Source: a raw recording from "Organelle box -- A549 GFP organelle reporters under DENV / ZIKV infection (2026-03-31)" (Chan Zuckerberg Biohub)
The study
Live A549 human lung adenocarcinoma cells, each well carrying one GFP-tagged organelle marker (SEC61B, TOMM20, EEA1, PEX3, CLTA or RAB11A), were imaged in 3D every 6 h in two uninfected wells, one dengue-infected well and one Zika-infected well. The collection allows organelles and cell morphology to be compared across these conditions.

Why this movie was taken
It is one of 9 fields of the dengue well C4 with the PEX3 marker; 17 uninfected fields (wells A4, B4) serve as comparison. It was not chosen for what it shows and may be uneventful. Left panel: GFP-PEX3, marking peroxisomes, as a maximum projection that may not span the whole cell depth, shown with gamma 0.7; the brightest parts can saturate. Right panel: the same field in label-free phase, one plane, reconstructed from brightfield. Four frames, at 0, 6, 12 and 18 h after the first; filming began a few hours after virus was added, dose not given. Scale 0.352 µm per pixel. No channel reports which cells are infected. Cells can move, divide or detach unseen between frames. Bleaching, drift and focus are not corrected.

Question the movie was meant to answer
Do the amount, brightness or distribution of peroxisomes, or the shape and number of cells, change over 18 h in a dengue-exposed well, and does any change differ from uninfected wells?

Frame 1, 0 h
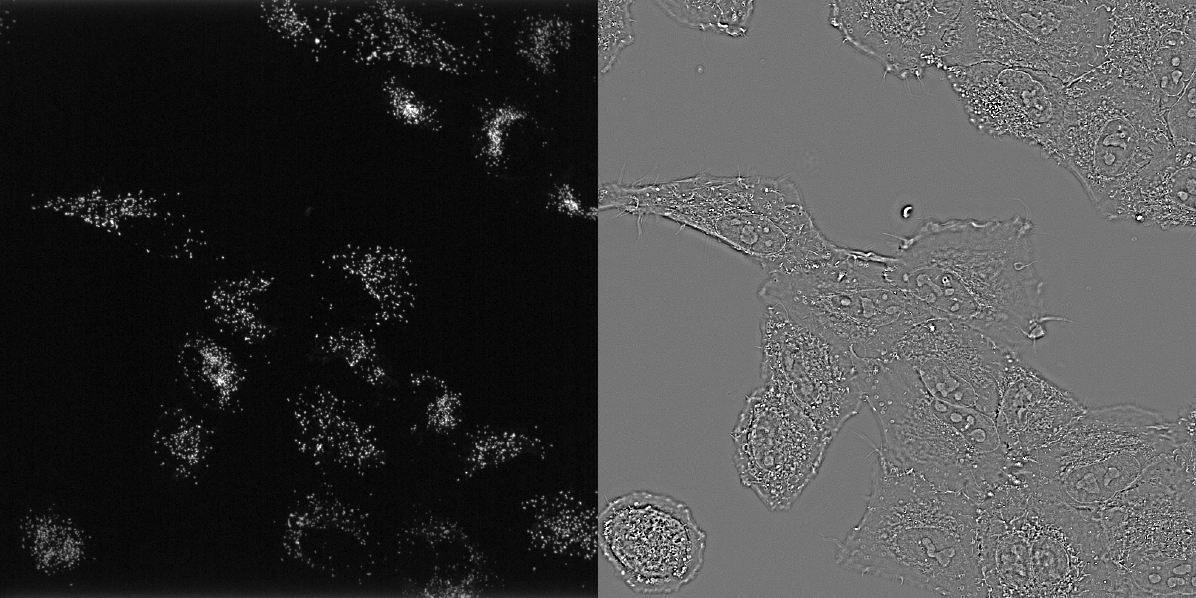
These A549 lung epithelial cells carry GFP-PEX3, a peroxisomal membrane protein that docks PEX19 as it delivers newly made membrane proteins. Peroxisomes shorten very-long-chain fatty acids, start ether-lipid synthesis and break down hydrogen peroxide. They also carry MAVS, which relays viral RNA detection into antiviral signalling. Dengue replicates on remodelled ER membranes, and in other work flavivirus capsid bound PEX19 and peroxisomes were lost. The experiment therefore asks whether these organelles thin out, dim or relocate, and whether cells round up or disappear.

At this first time point the peroxisome population looks intact. Almost every cell holds many separate puncta, with no obvious diffuse cytosolic GFP that would suggest PEX3 failing to reach peroxisomes. Many cells gather them beside the nucleus, often in a crescent around it, probably through microtubule-based positioning; others spread them more widely. Density already varies between neighbours, so a single sparse cell would say little about infection.

Most cells are flat, adherent and joined in islands, with distinct nuclei and nucleoli; some at free edges extend lamellae or thin fibres. One isolated, rounded, granular cell keeps its peroxisomes; it could be poorly spread, near division or stressed. Virus was added hours ago, but nothing here identifies infected cells.

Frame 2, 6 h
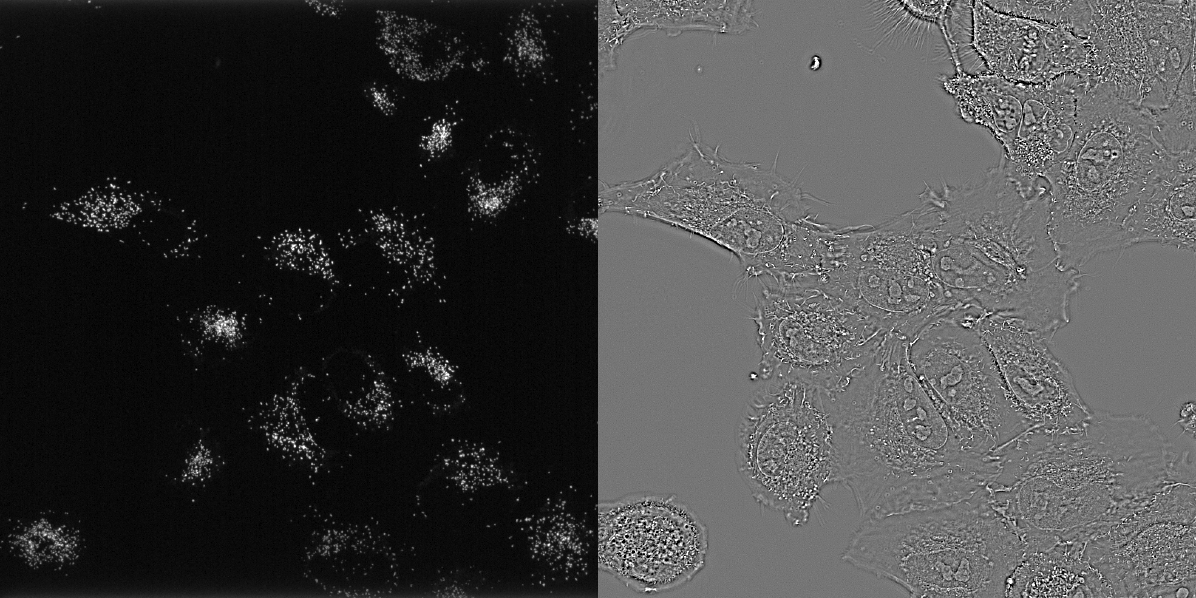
The peroxisome population holds at 6 h: cells keep dense, separate PEX3 puncta, with no obvious general loss or shift of GFP into the cytosol. What changes is their arrangement. In several cells of the central island, peroxisomes have gathered into a tighter cap on one side of the nucleus; in two left-hand cells the median distance from the cluster centre falls from about 8 to 6 µm. Dynein pulling them along microtubules toward the centrosome, which also reorients as cells migrate, would probably do this. Neighbours still spread theirs widely, so it is not a uniform response, and infection need not be involved.

The population is also dividing. In the upper island a contracted cell has lost its nuclear outline and lined up its chromosomes as a plate about 13 µm long, the look of metaphase. Its peroxisomes surround a clear central zone, probably kept out by the spindle. Beside it at the top edge, another contracted cell trails many retraction fibres, consistent with withdrawal or mitotic rounding.

Faint GFP arcs trace some nuclear edges, possibly a little PEX3 in the nuclear envelope or ER; similar faint wisps were present earlier. A spreading lamella now bridges the gap between two islands. The isolated round cell persists with its peroxisomes, so it was not caught in a brief division.

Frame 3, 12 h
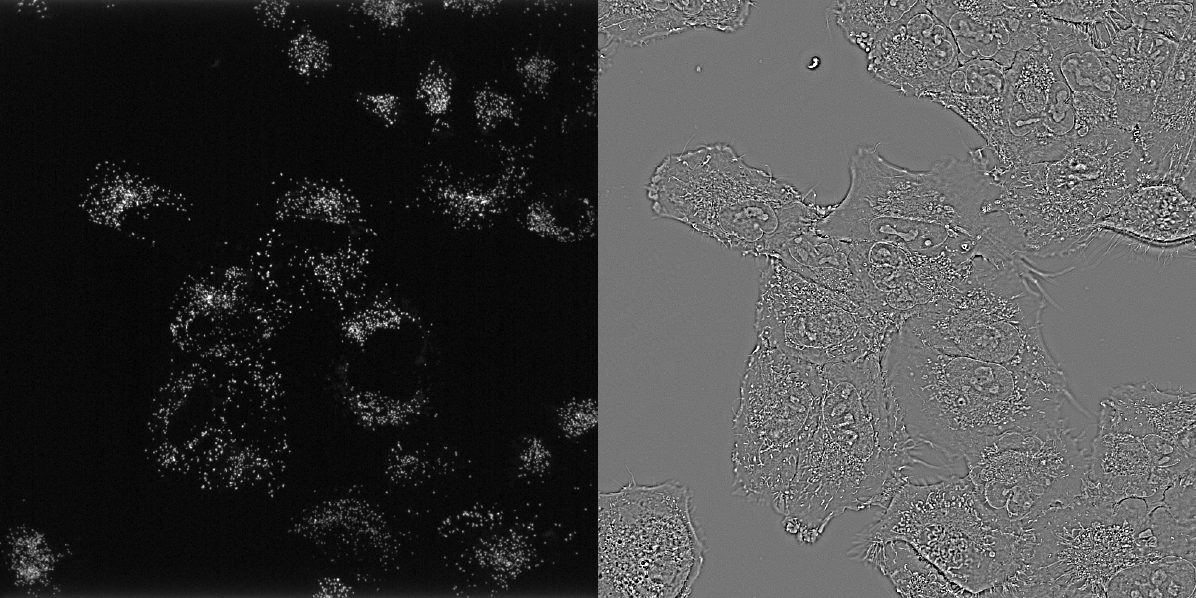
The peroxisome population still shows no general loss at 12 h; cells are redistributing it, and the tightening seen at 6 h has partly reversed. Along the left side of the central island, two cells that held compact clusters now scatter PEX3 puncta through broad, flattened bodies, beside a neighbour whose puncta were already loose. One keeps a bright focus among them, probably where microtubules converge. Spreading cytoplasm and a shifting balance of kinesin and dynein pulling could explain this without infection. Other cells still pack puncta beside the nucleus. Faint GFP again outlines one nuclear region, but the cytosol has not obviously filled with it.

Division probably continues: a newly contracted cell at the right edge trails retraction fibres, shows no nuclear outline and holds clumped, chromosome-like bodies, while its PEX3 puncta surround a clear central zone. That fits early mitosis better than simple withdrawal.

The isolated round cell has spread and grown angular edges but stays densely granular, so slow spreading and stress both remain possible. The cell to the left of the central island has withdrawn its long extension, while the upper island has pushed into open space. Widespread cell death is not evident.

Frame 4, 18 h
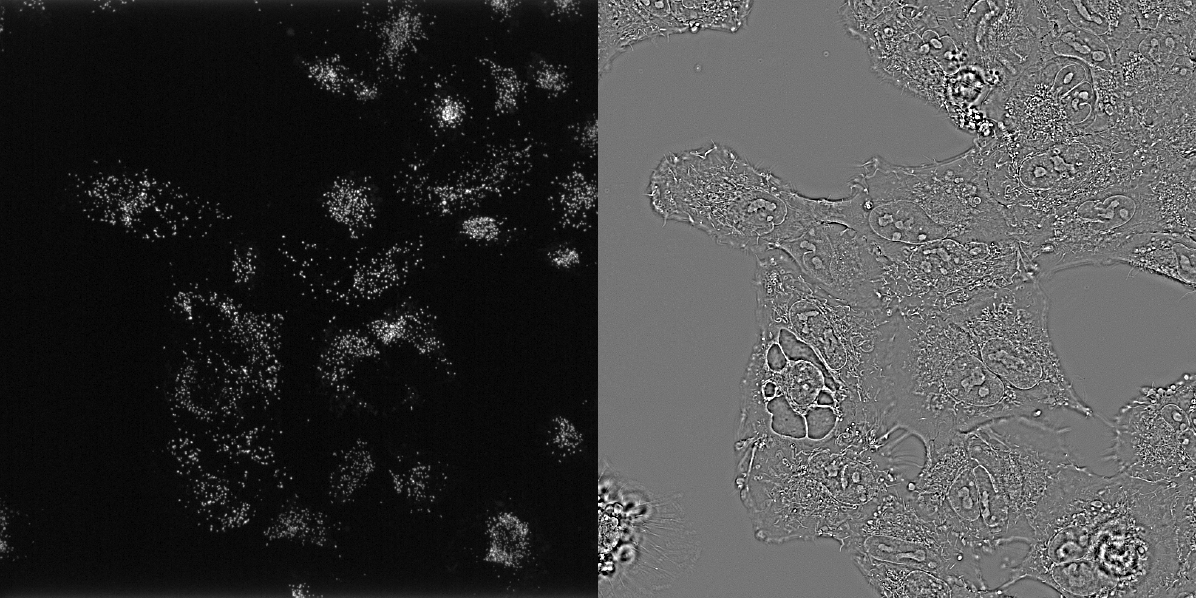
Several cells now show overt stress, yet peroxisomes remain plentiful across most of the field. On the left side of the central island, a cell has formed smooth vacuoles up to about 13 µm across around a central body that contains nucleolus-like spots. The body is about 14 µm wide, smaller than neighbouring nuclei, and PEX3 puncta form a collar between it and the vacuoles, so it keeps some cytoplasm of its own. Swollen endosomes, macropinosomes or ER could produce this; Zika-infected cells form large ER-derived vacuoles in other work [PMC6971992], but infection is unproven here. A neighbour internalised by another cell is also possible, and an adjacent nucleus bows along the vacuoles.

The isolated lower-left cell has contracted into a blebbed, granular mass trailing retraction fibres. Few of its puncta remain in view; death or withdrawal beyond the field could explain that. Granular, refractile bodies in the upper island and lower right may be dying cells or corpses being engulfed.

Elsewhere, cells keep rearranging compact and scattered peroxisomes, without obvious cytosolic GFP. Some stress is background: uninfected fields also contain vacuolated, blebbing and granular cells, so these few cells do not by themselves mark infection.

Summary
A549 cells keep many separate peroxisomes, which handle lipids and peroxide and carry MAVS for antiviral signalling; microtubule motors set whether they cluster or spread. PEX3, in the peroxisomal membrane, helps bring in new membrane proteins. Over 18 h these cells kept a punctate peroxisome population but rearranged it repeatedly. At 0 h some cells gathered peroxisomes beside the nucleus and others scattered them. By 6 h several central-island cells had tighter caps; by 12 h cells on the left of that island had dispersed them across broad bodies, which persisted at 18 h. Meanwhile the cells migrated, spread, bridged islands and divided: one cell showed a metaphase-like plate at 6 h and another looked mitotic at 12 h, each with peroxisomes around a clear centre. The isolated round cell spread by 12 h, then contracted and blebbed by 18 h with few puncta left in view. At 18 h one cell held large vacuoles around a central body, and granular bodies lay in the upper island and at lower right. Most cells stayed flat and attached.

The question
Partly answered. Distribution changed in both directions, cell by cell. Amount did not fall: detected puncta rose from about 1,170 to 1,410 while the cell-covered area grew from about 59% to 69% of the field, so puncta per covered area stayed nearly level (about 4% up). Isolated puncta dimmed by roughly 16%, but from a high start to the level of the other fields, so bleaching or focus could explain it. Four uninfected fields likewise kept puncta per covered area roughly stable (about 1% down to 15% up). They filled in more, reaching 89–100% cover with 52–84% more puncta, against 69% here and 84% in a second dengue field, whose puncta rose 15%. Weaker filling in the dengue well could reflect infection, but also seeding, migration or well position: it is one well, with two fields examined that may overlap. Vacuolated, blebbing and granular cells occur in uninfected wells too. No peroxisome loss is therefore visible; infected cells are unidentified, and infection may still be early or sparse.

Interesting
1. The vacuolated cell at 18 h keeps a collar of peroxisomes around its small central body. It could be swelling of endosomes or ER, or a cell enclosed by another; in entosis the inner cell sits in a large vacuole and the outer nucleus becomes crescent-shaped [PMC10907354]. The vacuoles are clear, their cause uncertain. Smaller vacuoles, up to about 8 µm, appear in an uninfected field and large ones in another dengue field. Dengue NS3 staining with ER, LAMP1 and membrane markers, plus vacuole counts in all wells, would separate these.

2. The granular body at lower right at 18 h lies beside two nuclei, and a dense, roughly ring-shaped PEX3 cluster overlaps only part of it. The cluster could belong to the host cell, gathered between its nuclei and the body, or to an engulfed neighbour. The partial overlap is clear, engulfment only possible; an uninfected field holds a similar body. Z-stacks, membrane and caspase-3 labels, and mixing two differently coloured cell populations would test it.

3. The dispersed arrangement seen in adjoining left-hand cells at 12 h and 18 h could reflect spreading, local signalling or infection passing between neighbours. I am moderately sure of the pattern, not its cause. Test by tracking cells every few minutes, measuring peroxisome distance from the nucleus against cell area and viral antigen, and disrupting dynein or microtubules.

